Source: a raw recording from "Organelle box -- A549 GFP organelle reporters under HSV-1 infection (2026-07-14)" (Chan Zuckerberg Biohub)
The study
Live A549 human lung adenocarcinoma cells, each well carrying one GFP-tagged organelle marker, are left uninfected or given mCherry-tagged herpes simplex virus 1 (HSV-1) at MOI 3 and imaged on a spinning-disk confocal every 3 h.

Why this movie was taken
It is one field of infected well C6, among 32 infected and 17 uninfected fields filmed with this marker; it was not chosen for what it shows and may be uneventful. Four panels of the same field: top left, GFP-tagged ATP1B3 (plasma membrane marker), maximum projection that may not span the cells' whole depth; top right, label-free phase reconstructed from brightfield, one plane; bottom left, the virus's mCherry, which fills infected cells, one plane; bottom right, Hoechst (DNA), one plane. Six frames, at 0, 3, 6, 9, 12 and 15 h after virus was added; 0.351 µm per pixel. Cells can move, divide or detach unseen between frames. Fluorescence has fixed contrast and gamma 0.7, and the brightest parts can saturate. Bleaching, drift and focus are uncorrected. Fields of one well may overlap and are not independent replicates.

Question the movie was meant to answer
Do the ATP1B3 signal, cell shape, nuclei and viral mCherry change over 15 h after HSV-1 is added, and if so, when and in which cells?

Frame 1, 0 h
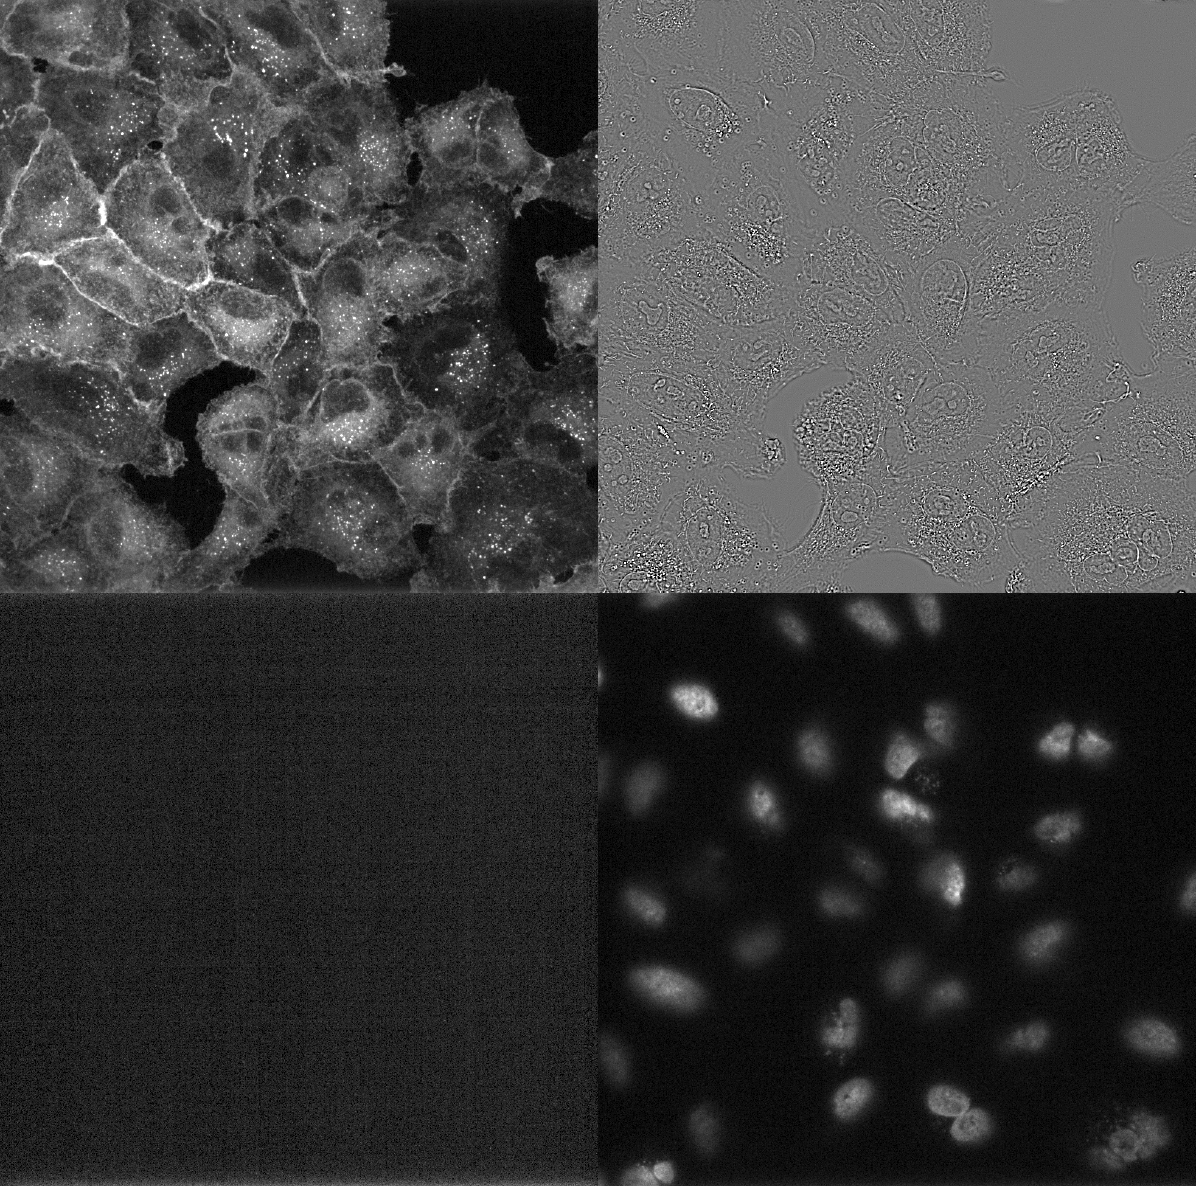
These A549 cells form a patchy epithelial sheet, spread flat and pressed against neighbours around a few bare gaps. ATP1B3 is the β3 subunit of the Na,K-ATPase. β subunits escort the catalytic α subunit out of the ER to the plasma membrane, where the pump exports sodium and imports potassium, sustaining the gradients that set cell volume and membrane potential. Here ATP1B3 marks the cell surface and is strongest along some cell-cell borders, where two membranes abut. It also sits in puncta clustered beside many nuclei, probably endosomes, lysosomes or secretory carriers. Levels differ between cells, so each cell is best compared with itself.

HSV-1 fuses with a host membrane, sends its capsid to the nucleus, and there expresses genes and replicates its DNA. At MOI 3, Poisson statistics predict that about 95% of cells receive an infectious particle, though not in synchrony. The experiment asks whether this takeover alters pump distribution, adhesion and nuclei.

At 0 h the viral mCherry channel holds only background, as expected before viral expression. Cells remain spread with intact contacts. Several have paired, lobed or fragmented nuclei with small DNA-positive bodies; these irregularities predate any visible infection and should not later be credited to the virus.

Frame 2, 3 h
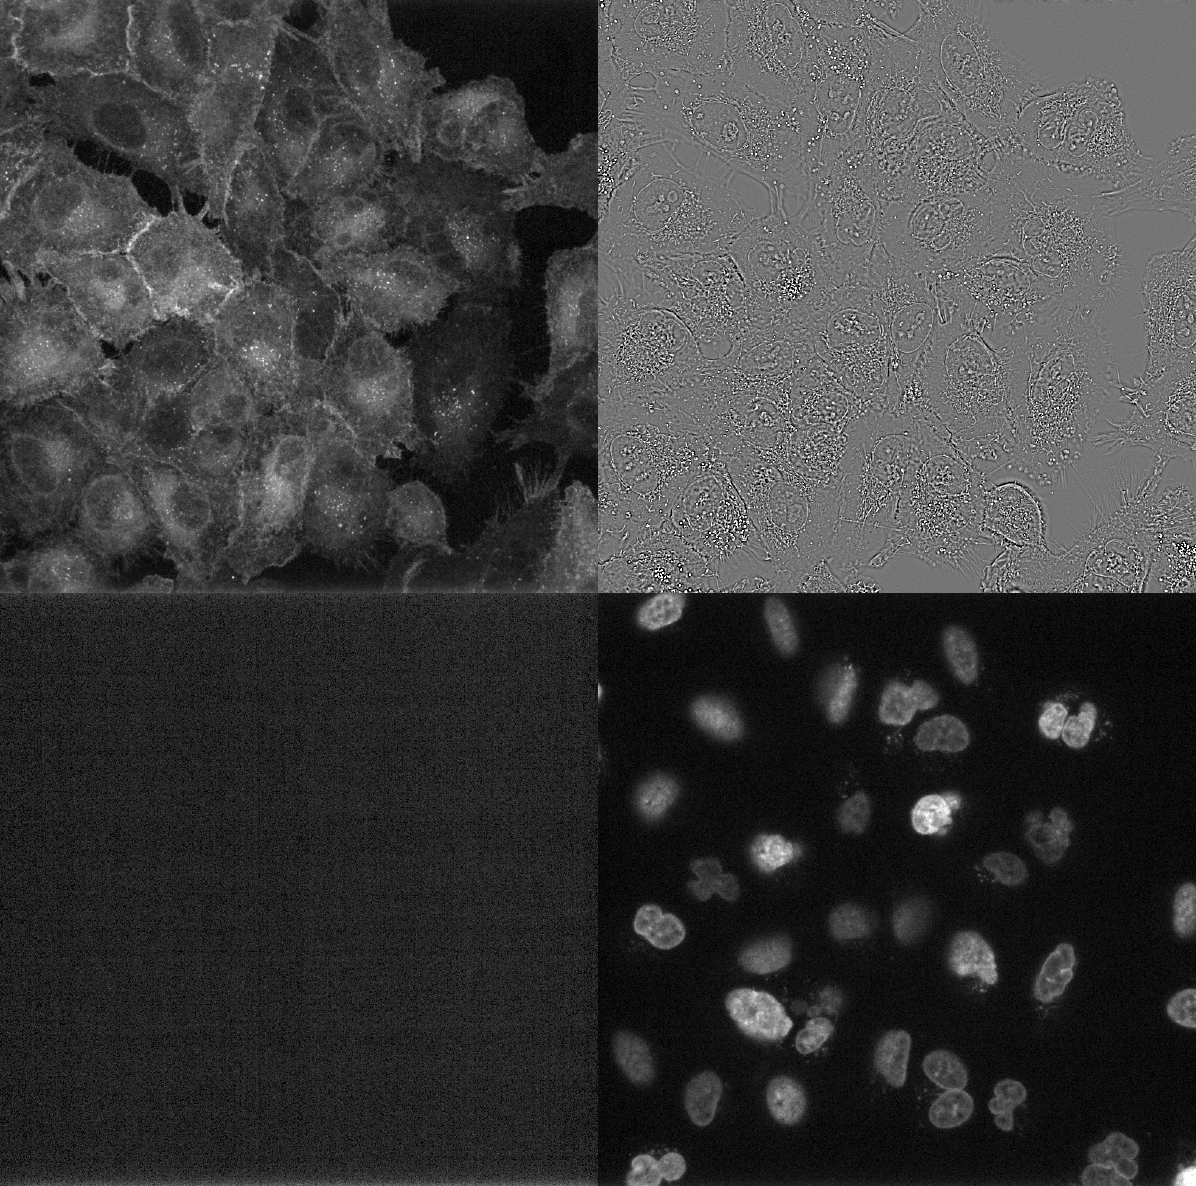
The cells are still migrating and remodelling the sheet, with no visible sign yet of viral takeover. They have filled the gap that ran through the lower part of the sheet, while small contacts have opened among cells in the upper part and along the bare margin. Thin ATP1B3-positive strands fringe these new edges, probably retraction fibres or filopodia. Uninfected sheets also close gaps at this stage and occasionally open small ones, so none of this can yet be credited to HSV-1.

ATP1B3 puncta are dimmer and fewer in many cells, and most bright borders have weakened, though one cluster keeps strong ones. Uninfected fields lose bright borders and puncta over the same three hours, though some lose less. This early change is therefore not specific to infection; bleaching, focal depth or recovery from handling could produce it.

Viral mCherry remains at background. By 3 h, HSV-1 typically has immediate-early and early genes active, so infection may be underway before enough reporter accumulates. Lobed nuclei look clearer largely because they are in sharper focus, not necessarily because they fragmented.

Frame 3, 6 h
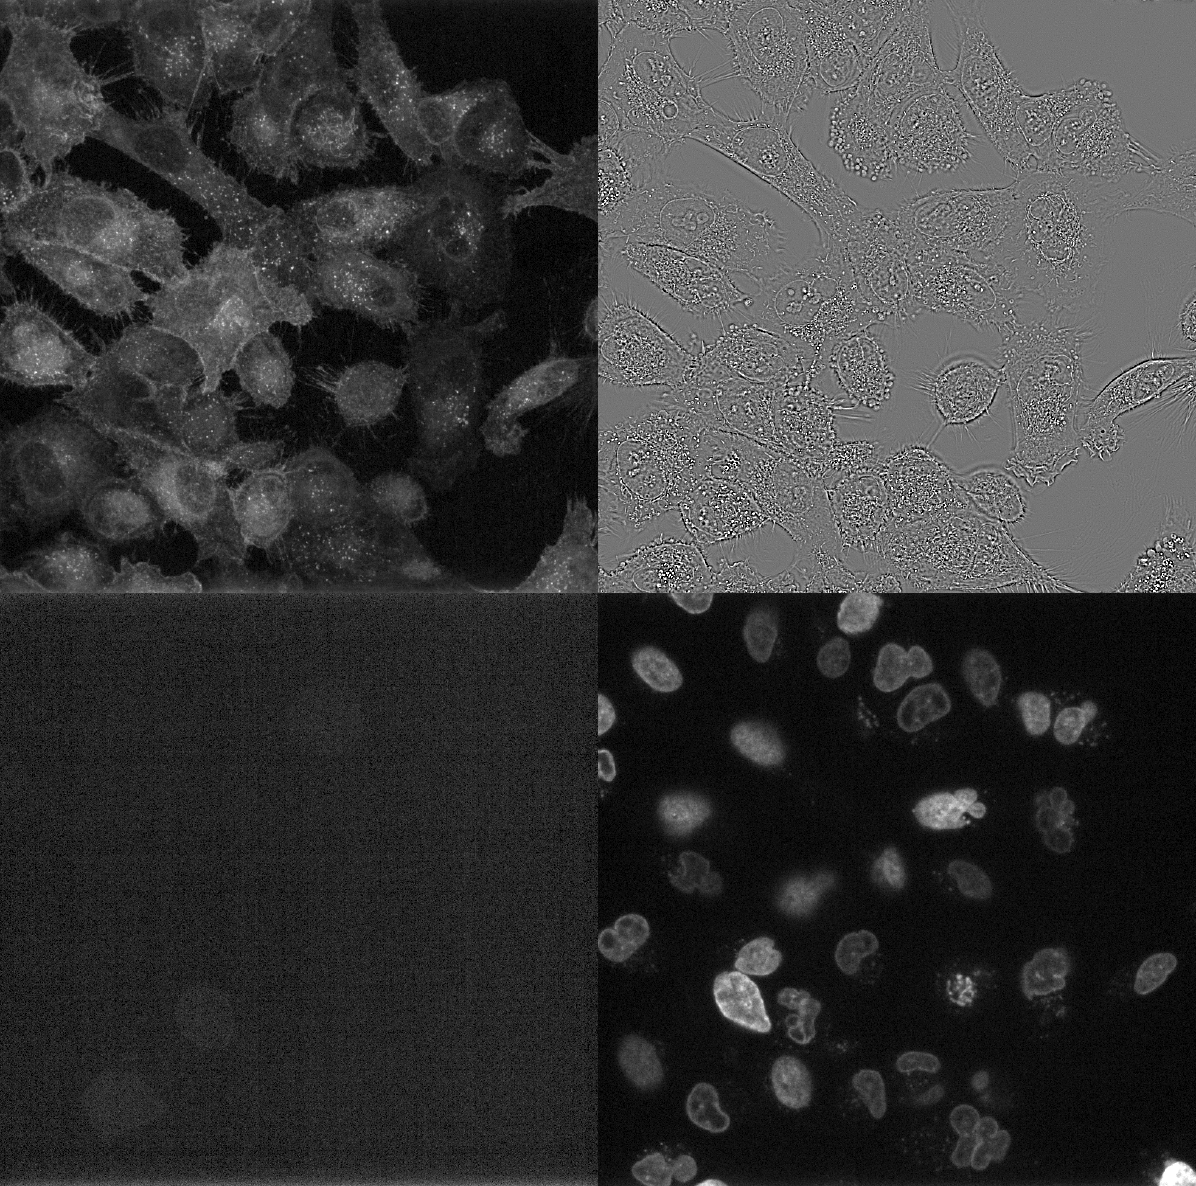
Infection is now becoming detectable as the sheet comes apart. Faint viral mCherry fills about three cells, one in the upper group and two at lower left, consistent with viral protein accumulating and fluorophore maturing. Their nuclei show Hoechst concentrated at the rim with a darker interior; in HSV-1 infection, expanding replication compartments push host chromatin outward (PMC6832731), probably the process here. Several cells without detectable mCherry have similar rims. About 30% of nuclei now carry one, against almost none in uninfected fields at 6 h, so the reporter probably lags behind nuclear infection.

Many cells have retracted into narrower or rounder bodies, opening wide gaps fringed by ATP1B3-positive fibres. Cell cover has dropped from about 89% of the field to 73%, whereas uninfected sheets spread further over the same interval. Retraction is therefore probably part of infection even where mCherry is undetectable; viral dismantling of microtubules, known for ICP0 (PMC2882321), is one candidate. The bright junctional borders have largely gone, but uninfected sheets lose many too, so this need not mean the pump is destroyed. In the upper mCherry-positive cell, ATP1B3 fills a bright, partly tubular network beside the nucleus, a possible early sign of endosomal or secretory remodelling.

One rounded, isolated cell has compacted, clumpy chromatin, suggesting early mitosis or dying-cell condensation.

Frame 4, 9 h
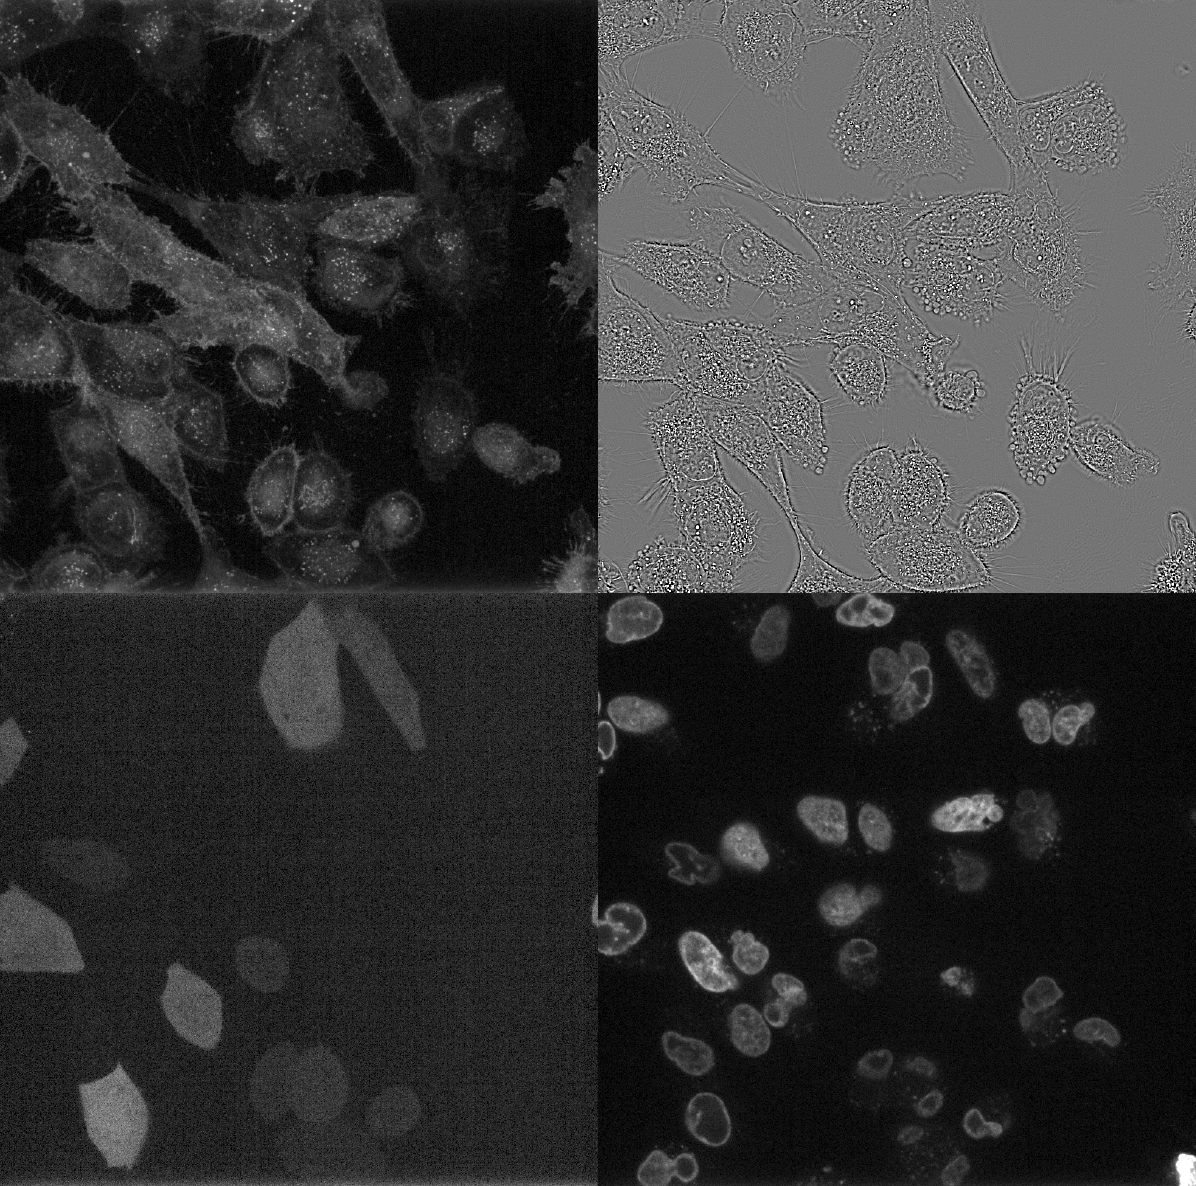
Viral expression has spread through much of the field: mCherry rises from three faint cells to about 13. The three early cells, or their immediate neighbours, are now among the brightest, while dimmer cells, including a rounded pair, are probably later in onset. This stagger fits variable virus dose and host state; with a common protocol, HSV-1 reporter onset differs by more than 3 h between cells (PMC5671993).

Nuclei now sort better with infection. Most mCherry-positive cells have Hoechst drawn to the rim around a darker interior, supporting expanding replication compartments; most negative nuclei stay evenly filled or mottled. The cells that were rimmed but lacked mCherry at 6 h are now nearly all positive, so the nuclear change preceded visible reporter. In the upper group, a positive and a negative cell that had a clear ATP1B3 border between them at 6 h now share one outline and even mCherry, with their nuclei clustered. Virus-induced fusion is the likelier reading, though overlap is not excluded.

Cells keep retracting, yet many negative ones stay long and spread. ATP1B3 persists at surfaces and in puncta, forms tubules beside the nucleus of the brightest lower-left cell, and its sharp rims on rounded cells probably reflect membrane seen edge-on. The isolated clumped-chromatin cell has shrunk and blebbed without dividing, favouring death over mitosis; it shows no clear mCherry.

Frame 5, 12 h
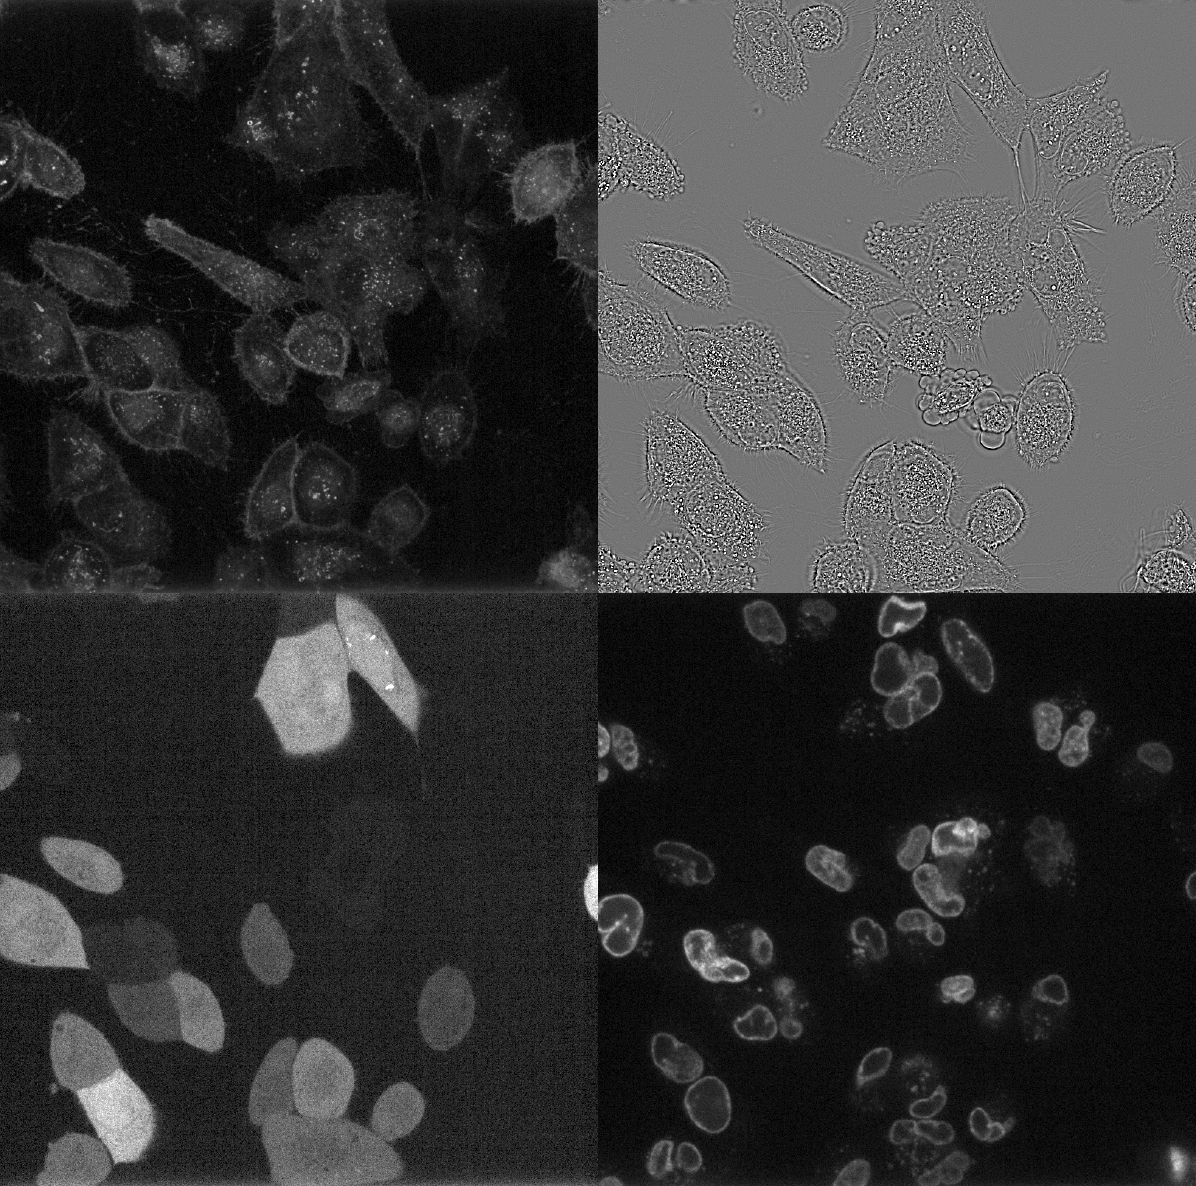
Infection has moved from scattered to widespread: about 22 cells now carry viral mCherry, and those positive at 9 h have brightened, the elongated upper cell nearly catching its broad neighbour. Large differences between touching cells suggest staggered onset; the central group is only just detectable. That elongated cell also contains a few intense mCherry spots, perhaps reporter aggregates or degradative compartments.

Chromatin follows. Most positive cells, including one newly positive beside the dying pair, have Hoechst-rimmed nuclei with dark interiors, consistent with continued growth of replication compartments. Most negative cells that were already rimmed at 9 h have now become positive, so rims again preceded reporter. Sharp mCherry steps at several contacts argue against widespread cytoplasmic mixing. The broad upper cell keeps clustered nuclei, one outline and even mCherry; since its nuclei lay in two bordered cells at 6 h, local fusion is likelier than long-standing multinucleation.

Many cells are more compact, and the bright, elongated central cells have retracted or moved. ATP1B3 is dimmer overall, far more than in uninfected fields at this time, so bleaching alone is unlikely to explain it. It still outlines some remaining contacts and forms coarser puncta in the broad upper cell, suggesting internal redistribution. Two blebbing cells lack clear mCherry, so their death cannot be tied to viral expression.

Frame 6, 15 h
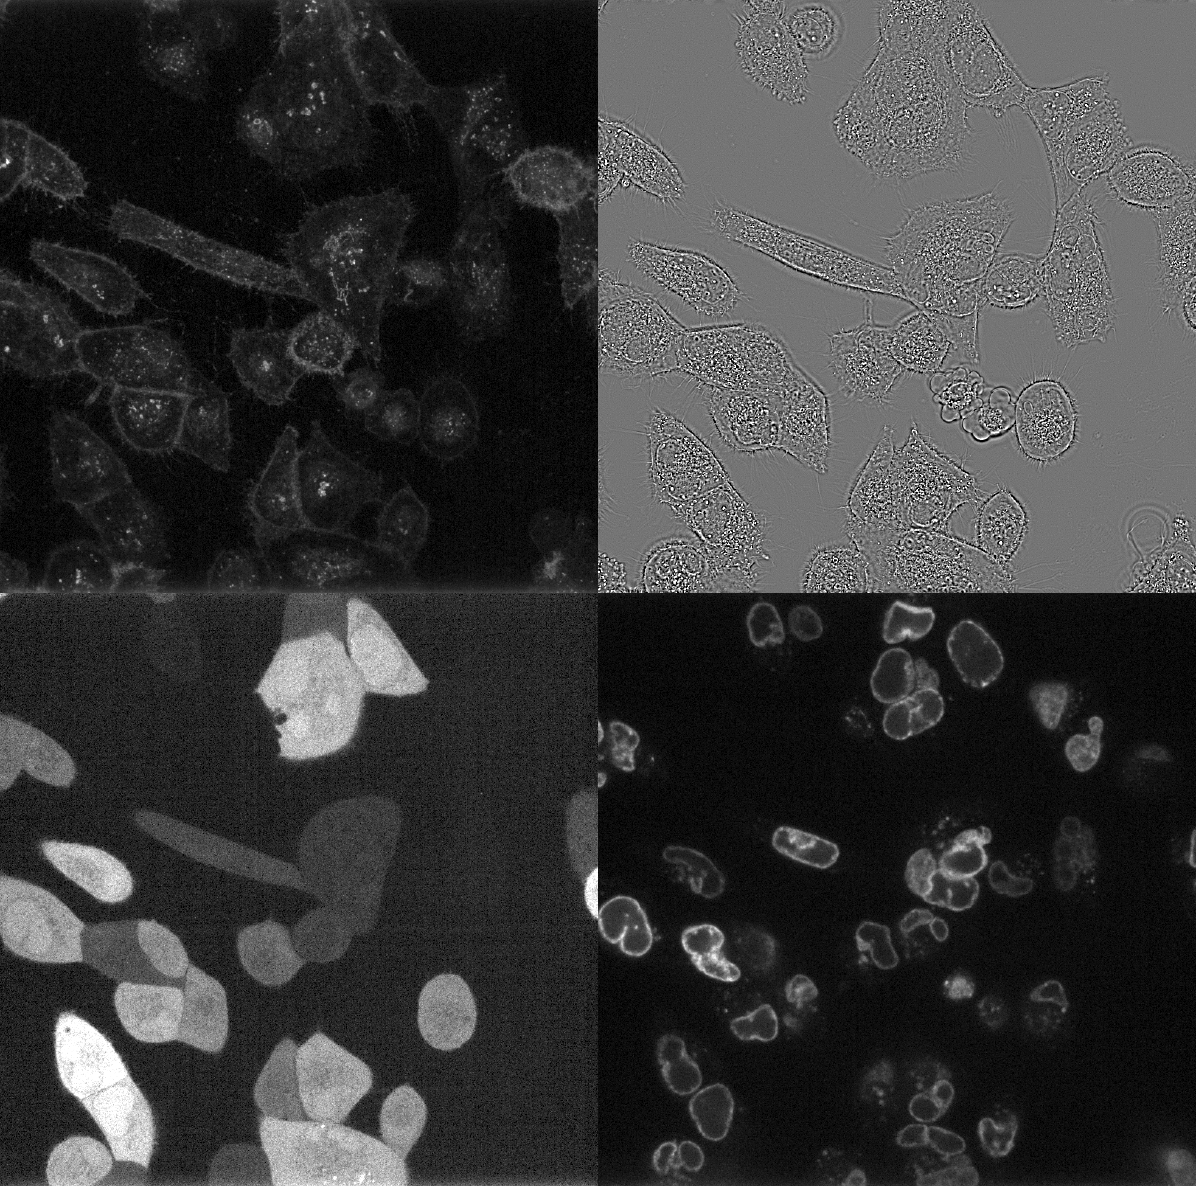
Viral expression has reached about 29 cells, and most earlier positives have brightened, though unevenly: in the lower-left pair the dimmer cell has caught its bright partner, both now near saturation. In the left cluster, three cells rose several-fold while the one that was brightest at 12 h stayed level, so its reporter output may have peaked. The central group and its spindle-shaped neighbour are now clearly positive. The spindle cell's nucleus has gained a chromatin rim, while the upper elongated cell has shortened and its nucleus widened, fitting growing replication compartments. Several bright cells hold more mCherry in the nucleus than in the cytoplasm, perhaps because organelles exclude reporter.

Intensity steps persist at contacts, again arguing against general fusion. The central group, which had separate outlines at 9 h, has drawn into one broad outline with clustered nuclei and even mCherry; local fusion is probable, though overlap remains possible. ATP1B3 there forms bright, partly tubular perinuclear structures, suggesting endosomal or secretory accumulation. Overall, ATP1B3 has dimmed to about 30% of its starting level, against 60–85% in uninfected fields. Negative cells here are as dim as positive ones, so the loss does not track reporter cell by cell.

The upper elongated cell's mCherry spots have vanished, so they were transient or left the focal plane. Several right-hand cells remain negative, as do the blebbing cells.

